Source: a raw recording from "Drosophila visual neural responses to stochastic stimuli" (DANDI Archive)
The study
The authors image neurons of the motion-detection circuit in the optic lobe of living flies viewing visual stimuli, and alter ion channel expression in single cell types to ask how the timing of excitatory and inhibitory inputs bears on the speed tuning of motion detection. Direction-selective T4 cells (light edges) receive excitation from Mi1 and Tm3 and inhibition from Mi4 and CT1.

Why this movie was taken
It is one of many recordings of individual cell types, in control and manipulated flies, and was not chosen for what it shows. This female carries RNAi against the potassium channel slowpoke in Tm3. Two-photon imaging (930 nm) of Tm3 axons with GCaMP6f, brighter when calcium rises; one grey panel. The 59.69 s excerpt (195 frames) comes from raw frames 2173-2952 of 11577, so 0 s is not the recording's start. Four raw frames are averaged per frame, about 0.31 s each at the stated 13 Hz (a header says 3 Hz, taken as an error), so faster changes are blurred. Lightly smoothed, fixed contrast, apparently already motion-corrected; no bleaching correction. Scale, orientation and stimulus times are not given. Horizontal stripes or uniform flicker are probably stray stimulus light.

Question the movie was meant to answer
Does the calcium signal in these Tm3 axons change over time during the visual stimulus session, and where and how?

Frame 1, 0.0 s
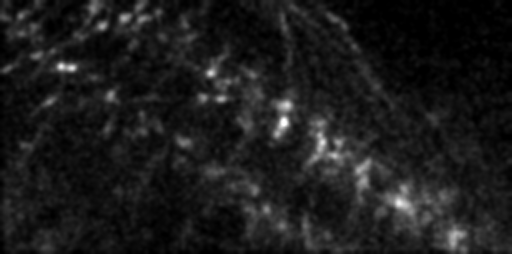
Tm3 neurons carry the "light got brighter" signal in the fly's visual system. Each Tm3 takes input from lamina cells, chiefly L1, in the outer medulla. It sends an axon to the deep medulla, where it excites T4 dendrites, very likely with acetylcholine (PMC5413067), and on to the lobula. Because neighbouring Tm3 cells view neighbouring points in space, their terminals form a retinotopic row. T4 computes direction by comparing this fast excitation with input from Mi1, Mi4 and CT1, so timing matters. Slowpoke is a potassium channel opened by depolarization and calcium together. Knocking it down should weaken repolarization and probably alter the timing of Tm3 responses. GCaMP6f follows the calcium that enters when a terminal depolarizes, though averaging to 0.31 s hides fine kinetics.

Here the Tm3 arbors show as a diagonal series of separate, knobby clusters, probably the terminals of adjacent columns in one synaptic layer. Thin, dim fibres beside them are probably axon shafts, and smaller varicosities lie in another part of the neuropil. A few boutons are much brighter than their neighbours. That could mean higher calcium, but also more GCaMP, more membrane in focus, or both, so a single frame cannot tell active terminals from resting ones. This frame, about a fifth of the way into the recording, is a starting point for comparison, not a known resting baseline.

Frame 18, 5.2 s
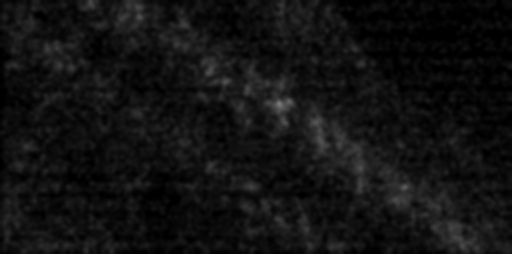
The Tm3 terminals probably lose most of their calcium together here as their visual drive stops. Boutons hold their signal until about 3.7 s, wavering as the tissue moves. Between 3.4 and 4.3 s columnar boutons and the varicosities of the parallel row fall to roughly 25-45% of their signal, and axon shafts to about 35-55%. The arbor then stays low to 5.2 s, with the same clusters faintly in place.

Movement is real but does not explain the loss. The boutons smear at 2.5 s while still bright, and they are blurred again at 4.3 and 5.2 s. Yet at 4.6 and 4.9 s the fine bouton pattern is about as distinct, relative to the arbor's brightness, as it was before the fall. Shafts dim with the terminals because they also contain GCaMP6f and probably share the calcium change.

Stray display light fluctuates from frame to frame until about 3 s and then turns into steady, fine stripes at 3.4 s, just before the drop. A varying stimulus probably gave way to a constant display, which would leave Tm3 with few light increments to report. One event cannot exclude a depth shift at the same moment, and without a control no slowpoke effect can be assigned.

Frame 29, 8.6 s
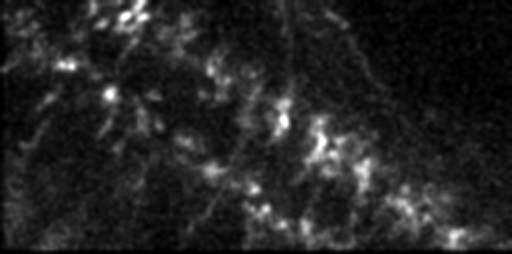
The Tm3 terminals probably fill with calcium again as visual drive returns. From 5.2 to 8.0 s they stay on a low plateau, without a steady climb, while fine detail comes and goes. At 6.8 and 7.7 s the boutons are well defined yet dim, so poor focus alone does not explain the quiet phase. Between 8.0 and 8.6 s the signal across the arbor rises about 2.8-fold.

The fairest comparison is 6.8 with 8.6 s, when the boutons are about equally distinct and in the same places. Most columnar clusters and varicosities are roughly 2-6 times brighter at 8.6 s, while the axon shafts gain about 1.3-2-fold. A larger gain in boutons than in shafts fits calcium entering mainly at presynaptic terminals. The rise begins at 8.3 s, when the fine stripes of steady display light vanish, which suggests a changed display.

The arbor also sharpens between 8.3 and 8.6 s, so movement makes the last step look more abrupt than the calcium rise was. The jump does not measure calcium amplitude, and by itself reveals no effect of slowpoke knockdown.

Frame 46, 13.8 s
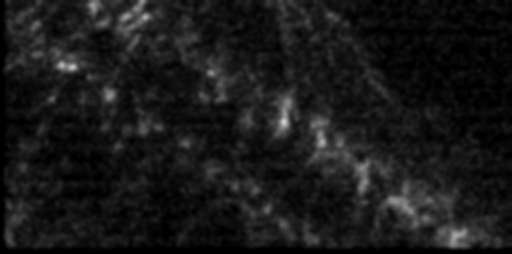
The Tm3 terminals stay in an active phase until about 13.5 s, while the tissue moves through the imaging plane. Their summed signal wavers but stays roughly 2-3 times that of the preceding quiet period, so movement does not end the phase. By 11.1 s a fan of axon shafts beside the columnar row stands out more clearly. From 11.4 to 12.3 s the boutons merge and soften in most frames, and the motion-correction borders jump. The clusters largely regain their shape by 12.9 s. Newly resolved fibres alongside reshaped boutons fit a different depth of the arbor better than selective calcium entry into shafts.

The fall by 13.8 s is different and is probably the start of calcium loss. Between 13.5 and 13.8 s most columnar boutons drop by about 17-35%, and most varicosities and shafts by about 20-40%. The clusters keep their places and their fine detail, so they are dimmer but no more blurred. The stripes of steady display light reappear at 13.5 s, just before the terminals dim, as they did at the previous loss. Lower Tm3 excitation after a display change would produce this. Without stimulus times neither the exact light change nor a slowpoke effect can be assigned.

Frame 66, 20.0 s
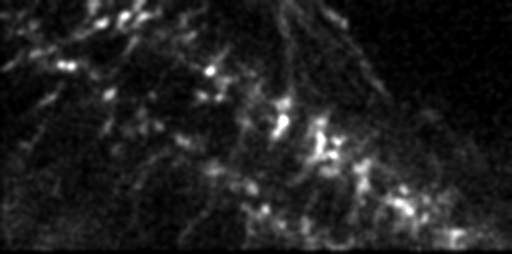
The Tm3 terminals pass through a second quiet phase and then refill with calcium. They continue to dim after 13.8 s and from 14.8 to 17.8 s stay at about 40% of the previous active level. Small swings in this phase, such as the rise at 16.0 s, when one cluster looks ring-like, and the low at 16.9 s, come with changing bouton shapes and probably owe much to movement. At 15.4 s the boutons are crisp but still dim, so the quiet phase is not simply a loss of focus.

The climb begins around 18.2 s, just as the stripes of steady display light disappear, and it continues to 20.0 s. Columns up the row pass halfway at about 18.5 s and the lowest at about 19.1 s. That order could reflect unequal drive across retinotopic columns or a tilted plane.

Compared with the equally crisp view at 15.4 s, most columnar clusters are 2-4 times brighter at 20.0 s and shafts about twice as bright. From 19.1 to 20.0 s, again in matched focus, one column gains half as much again while its lower neighbour changes little. Adjacent Tm3 cells seeing different light changes could do this, but so could a small depth shift. No slowpoke effect can be assigned.

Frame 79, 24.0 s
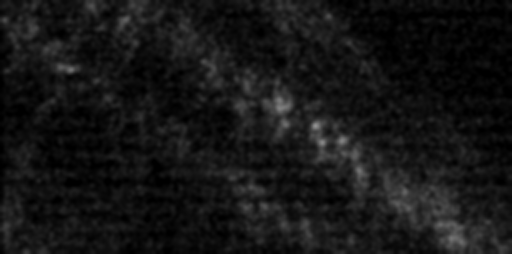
The Tm3 terminals lose about half of their signal between 23.4 and 24.0 s, probably because calcium falls at the end of another active phase. The fall closely follows the return of the fine display stripes at 23.4 s. Losses also began around 3.7 and 13.7 s, so three now lie about 10 s apart, each within a few tenths of a second of a change in stray display light. That favours a repeating stimulus that raises and lowers Tm3 excitation over an independent recurring brain movement.

Until then the terminals stayed active while the arbor moved. The clusters soften at 20.3 s, so the column that stood out at 20.0 s fades partly through blur, and they soften again at 21.2 s before sharpening by 21.5 and 22.5 s. At 23.4 s shafts and columnar clusters are clear while part of the parallel row of varicosities has faded, as a tilted or shifted plane could produce.

The last frame is also blurred, so movement hides boutons that may still be distinct. Softness alone would not halve the signal summed over whole clusters, although a shift in depth could contribute. Without a control no slowpoke effect can be assigned.

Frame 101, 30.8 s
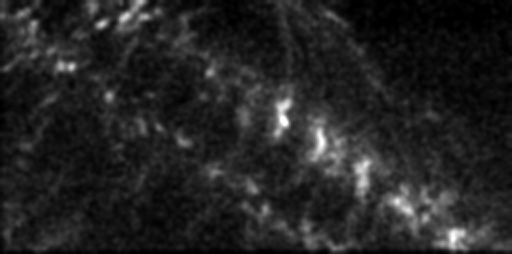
The Tm3 terminals recover more slowly this time, over about 2.5 s, after a quiet phase at roughly 40% of their active level. Through 28.0 s the clusters stay weak. They are nevertheless crisp at 25.8, 26.8 and 27.7 s, so focus does not return first and then reveal the arbor. The stripes of steady display light give way at 28.3 s to a brief flash of stray light. The terminals brighten a little by 28.6 s, dip again at 28.9-29.2 s and then climb to 30.8 s.

The rise is uneven. Boutons up the row reach their modest level by about 28.6-29.5 s and gain nothing more by 30.8 s, while columns further down brighten 1.7-2-fold after 29.5 s. Outer axon shafts gain about as much as these columns and the inner shaft hardly changes, so this step is not confined to terminals. A light change reaching adjacent columns in sequence could cause the order, but so could a tilted plane moving through focus.

Recoveries near 8.5, 18.5 and now 28.5 s start about 10 s apart and each follows a change in stray display light, which strengthens the case for a repeating stimulus. The early dip may reflect the particular light sequence or movement. Without a control, no slowpoke effect can be assigned.

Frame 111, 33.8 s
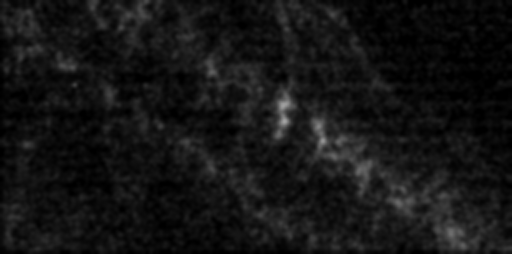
The Tm3 terminals lose about 60% of their signal between 33.2 and 33.8 s, the fourth loss at roughly 10 s spacing (near 3.7, 13.7, 23.7 and now 33.5 s). Columnar clusters and varicosities fall to about 30-50% without leaving their places, and axon shafts to about 50-60%. Stripes of steady display light return at 33.2 s, just before the fall. A drop in Tm3 excitation after a display change explains the timing and the larger loss in boutons than in shafts.

Before the loss, the active phase is unusually ragged. The arbor dims at 31.1-31.4 s, rebounds by 31.7 s with individual boutons newly resolved, blurs at 32.0 and 32.9 s, and sharpens at 33.2 s. The changing sharpness points to movement for part of this. The dip at 31.4 s, however, lowers even the signal summed across whole clusters by more than a third, so a depth excursion or a brief pause in calcium entry must add to the blur.

A crisp view at 31.7 s is nearly three times brighter than the equally crisp view at 26.8 s in the quiet phase. That comparison supports a calcium cycle that movement does not create. No slowpoke effect can be assigned.

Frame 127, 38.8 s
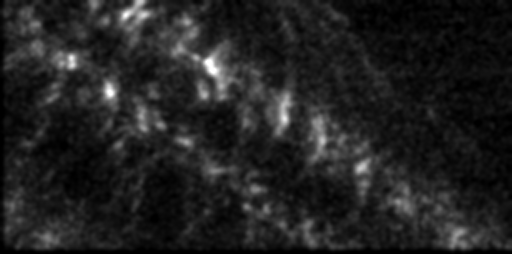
Tm3 terminals fill with calcium at the start of another active phase. From 33.8 to 38.2 s they stay dim without a steady climb, then the signal across the arbor nearly doubles by 38.5 s and holds at 38.8 s. Around 37.2 and 38.2 s small boutons are already well defined yet dim, so poor focus does not explain the low phase.

The step from 38.2 to 38.5 s is the clearest sign of calcium entry so far, because both views are equally crisp. Columnar boutons gain mostly 1.5-2.4-fold and varicosities of the parallel row 2-3.6-fold, but the axon shafts only 1.2-1.4-fold, as expected if calcium enters mainly at terminals. The far lower end of the columnar row hardly gains at first and brightens at 38.8 s.

This fourth recovery keeps the 10 s rhythm, about 5 s high and 5 s low, and the stripes of steady display light fade as it begins. A repeating light stimulus driving Tm3 is therefore the likeliest cause. The largest gains up the row and in the varicosities may reflect different retinotopic drive or a tilted plane. Newly visible fine neurites leave some role for movement.

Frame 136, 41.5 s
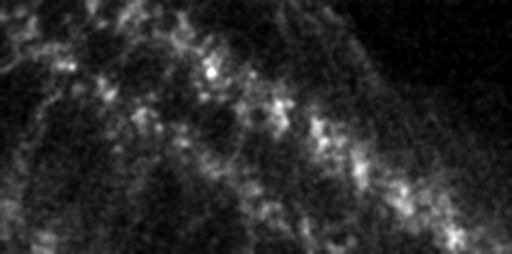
The Tm3 terminals stay in a high phase, but different columns peak at different moments. The strong signal up the row at 38.8 s is more than halved by 39.4 s, leaving compact boutons where branched clusters had been, while the terminals at the far lower end brighten by about half. From 39.7 to 40.6 s the lower half of the row carries most of the signal, as it did after the previous recovery. Tm3 responses to light onset are known to be brief, so a light change reaching columns in sequence could do this, but so could a tilted plane.

Movement clearly contributes: at 41.2 s axon shafts and single boutons are crisp, then at 41.5 s the shafts soften, another thin neurite appears, and both rows become broader and more evenly bright. Added calcium may contribute to that last gain. The fading up the row is local: between 38.8 and 39.4 s the signal over the whole arbor falls only about a sixth and remains about twice its quiet level, so it does not undo the calcium entry that opened this phase.

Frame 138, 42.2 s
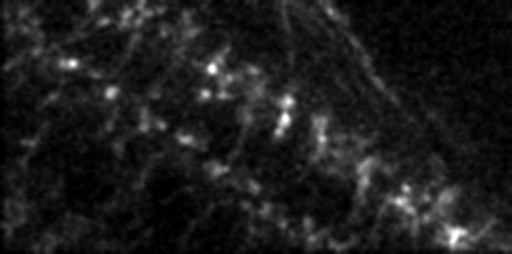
The Tm3 terminals are probably still in the high phase, and this change is mostly the arbor moving to a different depth rather than calcium draining out. At 41.8 s both rows soften and dim a little. By 42.2 s the broad clusters give way to compact boutons: one column becomes a string of three bright beads, while the next two columns down the row weaken and the far lower terminal sharpens into a branched star. Axon shafts beside the row become clearer at the same moment. A general calcium fall should not make them stand out, so a new, steadier plane fits better.

The beads are probably individual presynaptic swellings along one terminal, where GCaMP6f volume and calcium entry are both concentrated. Their brightness against weaker neighbours could reflect unequal drive to adjacent columns, but a tilted plane would do the same. The even brightness at 41.5 s now looks more like blurring or another depth than the added calcium I suggested.

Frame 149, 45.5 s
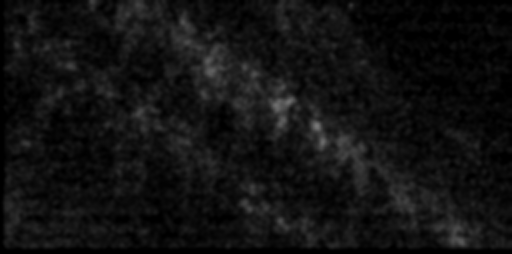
Tm3 terminals probably lose calcium here as the high phase ends, the fifth loss on the roughly 10 s rhythm. The columns are still bright at 43.4 s, when the stripes of steady display light return, and by 43.7 s the arbor's signal has dropped by about a third. At 44.3 s the evidence is clearest: boutons are nearly as finely resolved as at 42.2 s and the beaded column is recognisable in place, yet the arbor carries only about 60% of the signal. The lower end of the row and several varicosities lose half or more, while two middle columns lose little. Outer axon shafts also dim by about half but remain visible, and the inner shaft keeps its brightness.

Poor focus alone does not explain that. L1 is known to inhibit Mi1 (PMC6079023) and probably restrains Tm3 in the same way until light increments relieve it. Fewer increments would therefore leave Tm3 less depolarized, calcium channels would close and terminals would clear calcium.

The later fade is mixed: by 45.5 s shafts and boutons have blurred away, so a depth shift probably adds to it. The plane I called steadier at 42.2 s was not, since the arbor softened and clusters changed shape by 42.8 s. Display light seems to change from fluctuating to steady, but the exact stimulus is unknown, and without a control no slowpoke effect can be assigned.

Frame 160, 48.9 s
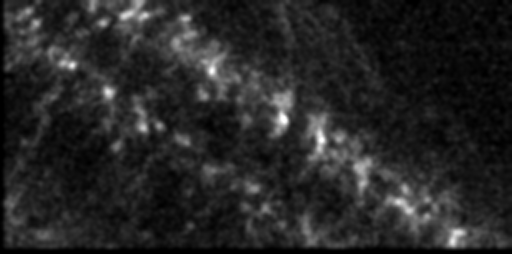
Tm3 terminals take up calcium again as a new high phase begins, the fifth recovery on the roughly 10 s rhythm, after a low phase broken by movement. From 45.5 to 46.8 s boutons and axon shafts sharpen together and the signal partly rises, although stripes of steady display light persist. The arbor then dims at 47.4 s, sharpens at 47.7 s and blurs at 48.3 s. These swings fit tissue moving in depth better than repeated calcium transients, though small unprompted calcium rises cannot be excluded.

The most useful comparison is 47.7 with 48.6 s, when the same columns are equally crisp. By 48.6 s boutons up the row and in one lower column are about twice as bright or more, and other columns gain a little, while the axon shafts are no brighter and the outer ones dimmer. By 48.9 s the lower columns have caught up and most of the row stands 1.3-3 times above 47.7 s, while shafts have gained only 1.2-1.3-fold.

Calcium entering at terminals would do this, and the stripes disappear just before the rise. A few bright beads beyond the upper end of the row change little, so unequal drive or a tilted plane may still contribute.

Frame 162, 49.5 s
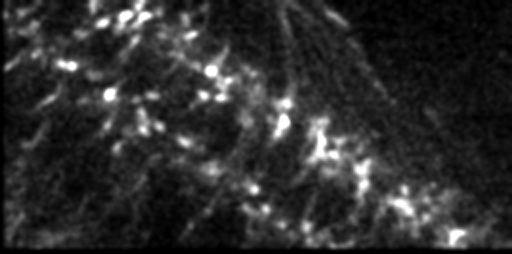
The Tm3 terminals probably go on filling with calcium here, and a moment of sharp focus exaggerates the rise. At 49.2 s both rows distort and soften. By 49.5 s boutons, axon shafts and fine neurites all sharpen and brighten together, and a patchy column resolves into two compact swellings. Tissue held still while the raw frames are averaged, or returned to a better depth, would concentrate each bouton's signal.

Focus is not the whole story. Since 49.2 s the signal summed over whole clusters, which softening changes little, has grown by about a quarter. In the equally crisp view just 0.9 s earlier, at 48.6 s, the arbor carried only about half as much signal, and this is now the brightest moment so far. Shafts brighten as much as boutons, so calcium may be rising along the axons too, or more of the arbor may lie in the plane.

Thin neurites now visible between and beyond the rows suggest Tm3 axons supplying two synaptic layers. Shafts converging outside the columns may be axons in a bundle, either leaving the medulla or arriving at the lobula, but this view cannot settle the neuropil. No slowpoke effect can be assigned.

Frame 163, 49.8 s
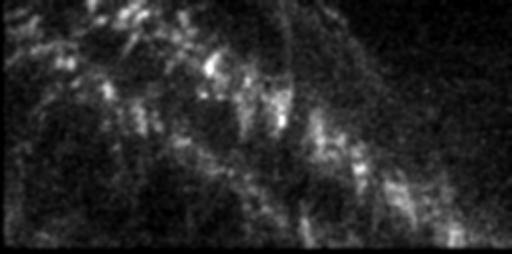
The Tm3 arbor shifts to another depth within one frame, so this dimming is probably mostly movement rather than calcium leaving the terminals. A global calcium fall would dim the boutons but keep their arrangement. Instead, the column with two compact swellings becomes a broad wedge with one bright spot low in it. The column just up the row, faint and patchy before, now shows as a long, tapering profile. The next column down the row loses its sharp branches, the parallel row's varicosities weaken into a diffuse band, and a short neurite brightens at that row's lower end.

The elongated profiles probably show other branches of terminals that extend through the layer. GCaMP6f can lose much of its signal in 0.3 s, so some calcium decline could be hidden here, but the high phase need not have ended. The arbor still carries more than twice its usual quiet-phase signal, and the display stripes that accompanied earlier losses have not returned.

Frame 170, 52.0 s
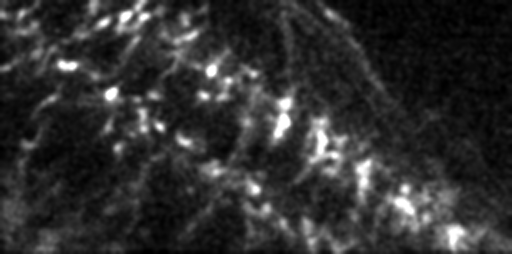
The Tm3 terminals are probably still in the high phase, so the dimming at 49.8-50.5 s did not end it; the arbor mostly moved out of a favourable depth and back. By 51.1 s the wedge-shaped column is again two compact swellings, as at 49.5 s, and shafts and small varicosities sharpen with it. At 51.4-51.7 s the swellings merge into a taller, softer profile, then separate again by 52.0 s. Calcium can fall and rise this fast, but it would not repeatedly rearrange a terminal and restore it.

The fairest calcium comparisons are between equally crisp views. At 52.0 s the arbor matches its brightness at 49.5 s, so calcium has probably stayed near its highest level of the movie. From 51.1 to 52.0 s the columns gain about 7-35%, and focus is no better at 52.0 s, so some further calcium entry is likely in this recovery, although a slightly different plane could add to it.

A thin process now runs from the next column down toward the parallel row. This strengthens the idea that single Tm3 axons supply both layers, though the link is not traced completely.

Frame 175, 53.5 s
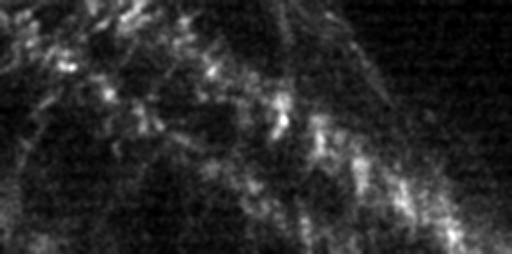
Tm3 terminals probably begin to lose calcium at 53.5 s, the sixth loss on the roughly 10 s rhythm. From 52.0 to 53.2 s the high phase continues while the arbor moves: the column with two swellings merges into one elongated profile at 52.6 s, then separates by 53.2 s with a forked upper part. Fine neurites and varicosities also fade from 52.3 s, so that earlier weakening is probably mostly a depth change.

The last step differs. By 53.5 s most columnar boutons and varicosities dim in nearly the same places, while the outer axon shaft remains distinct, as expected if calcium falls mainly in terminals. Faint stripes return with the drop, as near 43.4 s, which fits reduced excitation after a display change. But boutons soften too, and a lower column becomes longer and stays fairly bright, so movement or unequal drive to columns may contribute. Whether this is a light-off response, or altered by slowpoke knockdown, cannot be assigned.

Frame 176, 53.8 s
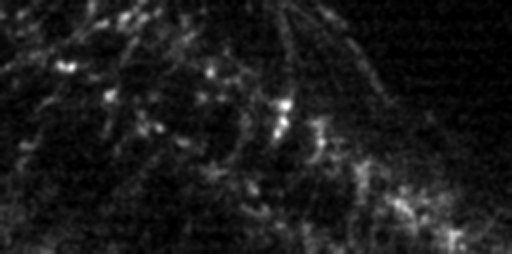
The Tm3 terminals are probably losing calcium as the low phase sets in, while the arbor also snaps into sharper focus. Axon shafts, including one entering the top of the beaded column, stand out more clearly at 53.8 s, and varicosities tighten into small points. Yet the lower columns in the row dim and thin, and signal between boutons falls. Poor focus would not dim terminals while sharpening shafts, so this resembles 44.3 s and modestly supports falling calcium, with Tm3 excitation probably waning.

The loss is uneven. The beaded column stays bright, its upper bead gaining, and a few varicosities hold. Those terminals may still be driven or clear calcium more slowly, but sharper focus could also concentrate their signal and mask a fall. One lower column becomes forked and another shortens, so depth has changed too, and part of the diffuse loss is less blur. The softening at 53.5 s was therefore probably brief movement.

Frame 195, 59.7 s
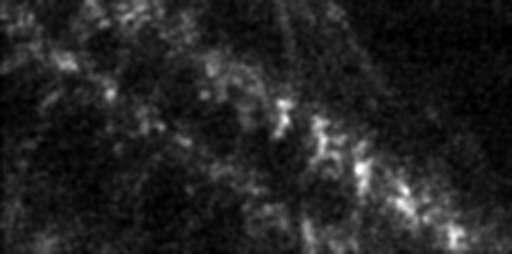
Tm3 terminals pass through a low-calcium phase and begin to refill, the sixth recovery on the roughly 10 s rhythm. The loss is slower than before: after the step at 53.8 s the signal declines for about 3 s, reaching its lowest near 56.9 s, whereas earlier losses were nearly complete within about 1-1.5 s. Terminals leaving this movie's strongest active phase may need longer to clear calcium, or some drive may persist. Blurring near 55.1 and 55.7 s adds to the fade, but at 56.3 s the boutons are crisp and still dim.

A partial return at 57.2-57.8 s starts before the last of the display stripes fade, and a stronger rise follows by 58.8 s. Compared with 54.8 s, the middle columns are 1.4-1.8 times brighter at 58.8 s although the outer shaft is no brighter and its lower part is dimmer. Calcium entry at terminals explains this better than focus. The upper and far lower ends of the row have hardly gained yet. By 59.7 s the lower columns gain while the beaded column eases, a downward shift also seen after earlier recoveries; sequential drive or a tilted plane could cause it.

The beaded column's brightness at 53.8 s did not last, so I overread it as sustained drive. Overall, a repeating Tm3 calcium cycle, very probably stimulus-driven, stands out through the movement; no slowpoke effect can be assigned from this fly alone.

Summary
Tm3 neurons report light increments: light reduces L1's output, which probably relieves Tm3 of inhibition, as is known for Mi1 (PMC6079023). Tm3 depolarizes, calcium enters its terminals, and acetylcholine is released onto partners including T4. GCaMP6f follows that calcium. Here the terminals form a row of columnar bouton clusters, with a parallel row of smaller varicosities and thin axon shafts beside them.

Over 59.7 s the arbor alternated between active and quiet phases of about 5 s each. Signal fell near 3.7, 13.7, 23.7, 33.5, 43.7 and 53.5 s and began to return near 8.5, 18.5, 28.5, 38.5, 48.5 and 57-58.5 s, a cycle of about 10 s. The third recovery was slow, reaching its active level only after about 29.5 s, and the sixth loss took about 3 s. Active phases averaged about twice the quiet level; the strongest ran from 49 to 53.5 s. The first and last frames both lie in active phases, and there was no lasting loss of signal.

Movement is also real. Boutons blurred, merged and changed shape, as at 2.5, 11.7 and 49.8 s, often about once a second. But the blurring is as common in active as in quiet phases, so it adds jitter and does not create the cycle.

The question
Yes. Signal in these Tm3 axons changes over time in a repeating cycle, and calcium very probably rises and falls with it. Columnar boutons and the parallel varicosities swing about 1.8-3-fold, axon shafts about 1.5-2-fold. The best evidence comes from equally crisp views: 6.8 against 8.6 s (3.4-fold), 15.4 against 20.0 s (2.7-fold), and the single step from 38.2 to 38.5 s, when the arbor nearly doubles while shafts gain only 1.2-1.4-fold.

The reshaping at 49.8 s is poor evidence for calcium loss, because the depth changed. Absolute calcium and fast kinetics cannot be read from these frames. Three other slowpoke-RNAi flies show a similar 10 s cycle with roughly 2-fold swings. One control fly shows it with swings of only about 1.2-fold, but a single control imaged in a different field cannot establish a slowpoke effect.

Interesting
1. Stray display light reveals two stimulus states. In quiet phases it forms steady fine stripes, and in active phases it fluctuates about three times more from frame to frame; the switches precede or accompany the calcium changes, usually by a few tenths of a second. Because it is measured outside the tissue, dim tissue does not merely reveal it. Tm3 is probably driven by a flickering, perhaps stochastic, display and rests during a constant one. Moderate to high confidence. Align the recording with the stimulus log.

2. After five of six recoveries, brightness shifted down the columnar row, with lower columns often lagging by 0.3-0.6 s, and more after 28.3 s. A light change crossing neighbouring columns, or differing drive, could do this, but so could a tilted plane. Low to moderate confidence. Map each column's receptive field and image a volume with a calcium-independent red marker.

3. The sixth loss, after the strongest active phase, was slower than the others. A larger calcium load may have taken longer to clear, and weaker slowpoke current could in principle prolong terminal depolarization, but movement or a different light sequence is also possible. Low confidence. Compare decay times after matched stimuli in control and slowpoke-RNAi flies.

